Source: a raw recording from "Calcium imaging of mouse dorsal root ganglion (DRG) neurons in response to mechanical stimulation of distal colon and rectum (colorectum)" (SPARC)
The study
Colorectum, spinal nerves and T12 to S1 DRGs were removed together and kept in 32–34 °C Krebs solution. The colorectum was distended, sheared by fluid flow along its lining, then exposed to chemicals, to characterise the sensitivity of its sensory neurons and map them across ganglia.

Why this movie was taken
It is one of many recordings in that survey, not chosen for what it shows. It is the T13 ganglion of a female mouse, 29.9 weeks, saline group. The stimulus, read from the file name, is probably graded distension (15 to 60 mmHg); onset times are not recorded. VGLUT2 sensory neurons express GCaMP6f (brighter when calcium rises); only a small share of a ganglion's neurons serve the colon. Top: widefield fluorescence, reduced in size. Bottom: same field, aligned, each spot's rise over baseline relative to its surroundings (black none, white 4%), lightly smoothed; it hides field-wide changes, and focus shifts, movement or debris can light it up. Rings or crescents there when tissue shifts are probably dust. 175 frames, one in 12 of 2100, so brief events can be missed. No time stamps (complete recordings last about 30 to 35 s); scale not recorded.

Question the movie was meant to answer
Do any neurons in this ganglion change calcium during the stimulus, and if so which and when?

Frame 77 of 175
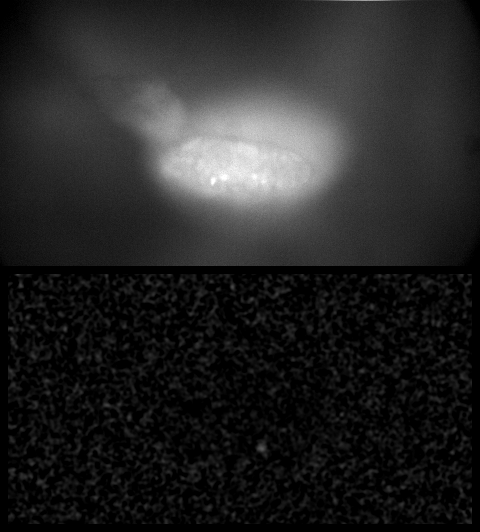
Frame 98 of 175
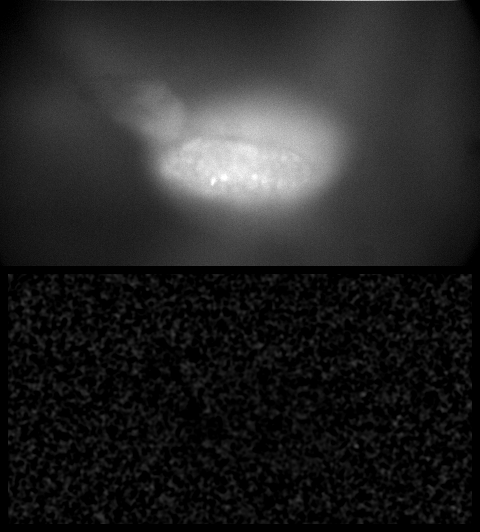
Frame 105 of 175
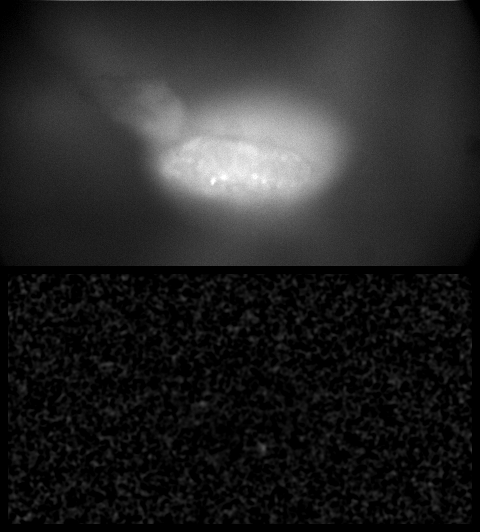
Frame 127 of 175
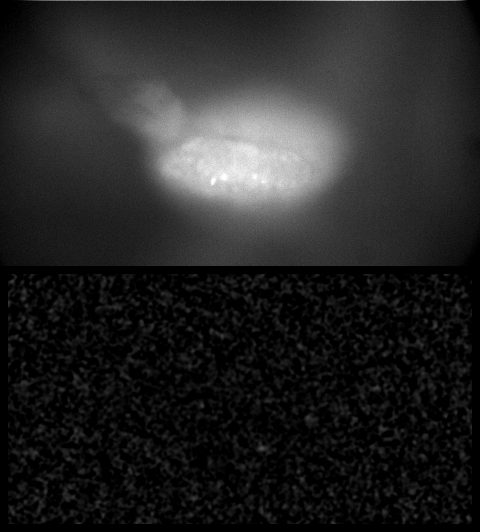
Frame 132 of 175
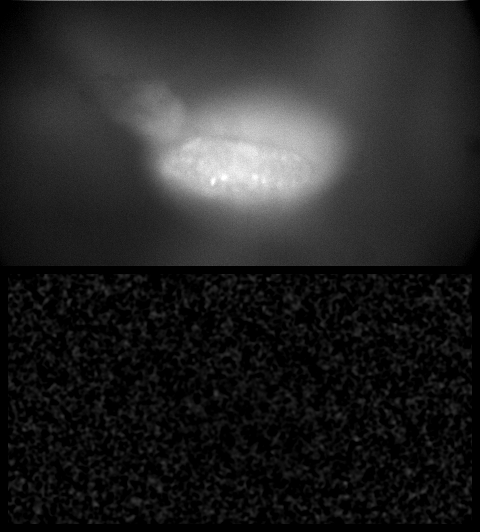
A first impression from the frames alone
One T13 neuron rises with each of three evenly spaced ganglion displacements. Frames: the same cell-sized spot rises at about 70-94, 103-130 and 135-161 by roughly 1.4 to 1.9% and is absent between episodes. The ganglion is displaced over nearly the same intervals. In the two abrupt steps the cell lags the tissue by about one or two sampled moments, which a pure movement artefact should not do. Bright neighbours stay level. Knowledge: colonic afferents at this level run in the lumbar splanchnic nerves, and stretch-evoked spikes load somatic calcium. Inference: it is probably a slowly adapting, distension-driven afferent. The recording has no pressure trace, and a depth shift specific to this cell is not excluded.

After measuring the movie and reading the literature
A T13 neuron answers three gut-stretch steps
One nerve cell in a mouse spinal sensory ganglion brightens during each of three evenly spaced tissue shifts that are probably gut inflations, lagging them slightly and switching off while the tissue is still displaced, so it looks like an ordinary gut-stretch sensor and not a movement artefact.

A nerve cell that reports gut stretch should brighten when the gut is inflated, stay bright while it is held, and dim afterwards. Inflation also tugs the ganglion, and a moving or refocusing cell can mimic this. No pressure log or calcium-insensitive reference exists for this movie, so the stimulus is inferred throughout.

What is seen: one soma, in 3 of 3 episodes, rises by 1.5, 1.6 and 2.0%. None of 624 control positions exceeded 0.56% in any episode. The difference maps show a single spot with no bright/dark pair. Averaging or our processing is an unlikely source: the rise is in the unaligned deposited pixels and holds for four apertures. The deposited file was itself aligned, with jumps at frames 135 and 159, but episodes 1 and 2 have none.

Movement does not explain it well. The cell lags the abrupt shifts by 1.6 sampled frames (1.1-2.1), while the ganglion-wide shared signal does not lag (-0.3); six step-locked L6 cells also lag, by 0.9-3.5. After the third episode the ganglion is still displaced by 0.45 px, nearly as in episode 2, yet the cell is at -0.15% against +1.18%. With shared signals removed this difference is still 1.15%, beyond all 356 controls. Modelled refocusing should brighten the bright neighbours more, and they do not rise.

Against this reading: removing shared signals cuts the third response from 2.0 to 0.7%, the gradual first episode shows no lag, the cell has earlier bumps of similar size to any first-step response, and two edge spots follow the episodes weakly. A depth shift special to this soma stays possible at about 8%.

What is inferred: the 32-frame spacing matches the four graded shifts of one L6 recording and the paper's steps of 15, 30, 45 and 60 mmHg, so the episodes are probably the last three steps. That the cell serves the colorectum, its threshold class, and slow adaptation are untested; calcium decay smooths firing, and pull on the nerve would look similar.

Repeats: step-locked neurons appear in 1 of 4 other distension movies and not in the 1 shear movie. This soma could not be found in 2 other layers, where it is out of focus.

The nearest paper, PMC7991386, already reports 456 such colorectal neurons, many in T13, under these steps. Nothing beyond one more example, checked against movement, is new. I judge it an ordinary distension-driven afferent, about 85% likely.

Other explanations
1. Depth or tilt shift special to this soma: about 8%. For: a tissue-wide signal follows displacement, and regressing it out takes 30-63% of the effect. Against: lag, switch-off while displaced, no rise in bright cells that refocusing should brighten more. Not excluded; in-plane shift is only a proxy for depth.
2. In-plane movement: about 1-2%. A 0.5 px error gives at most 0.57%, and the maps show no bright/dark pair.
3. The file's own alignment or our sampling: under 1%. Episodes 1 and 2 have no jump; flicker frames give 1.76% vs 1.70%.
4. Spontaneous activity that happens to match: about 2%. Three onsets and offsets match, though early bumps exist.
5. Real calcium, but driven by pull on the nerve or ganglion and not by the gut wall: about 3-5%. No test here separates this from gut stretch; it predicts grading with displacement, which is weak (1.3-fold against 3.5-fold).

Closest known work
PMC7991386 (opened) is nearest: same preparation, indicator, steps and T13; reports many distension-responsive neurons and the movement problem. Left over: only this one extra cell, and a lag and switch-off check for it that I did not see there. That is a check, not new biology.
PMC6513768 (opened by keyword): 791 colorectal afferents, same steps, L5-S1; Figure 3 caption covers graded distension. Differs: lumbosacral, pelvic pathway.
PMC6288476 (opened by keyword): review; splanchnic somata are thoracolumbar; mesenteric afferents are often rapidly adapting with noxious thresholds.
PMC3791392 (not opened; abstract only): stretch-activated firing of afferent endings in mouse colon.

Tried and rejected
First trace used a wrong panel offset (10 rows) and showed nothing; corrected in a check. My earlier statement that no other spot follows all three episodes was too strong: 193,140 and 167,170 do so weakly; both sit at the ganglion's edge, and I do not count them as neurons. Spots 240,142 and 307,173 rise only late, around frames 155-172, and are negative in episode 3. Same cell in Lyr1 and Lyr3: best r 0.30 and 0.28 within 15 px, no match. Reading a 15 mmHg response: undecidable. Displacement model alone explains R2 0.57 of the trace, 0.78 with an episode box; box times came from the cell, so descriptive only.

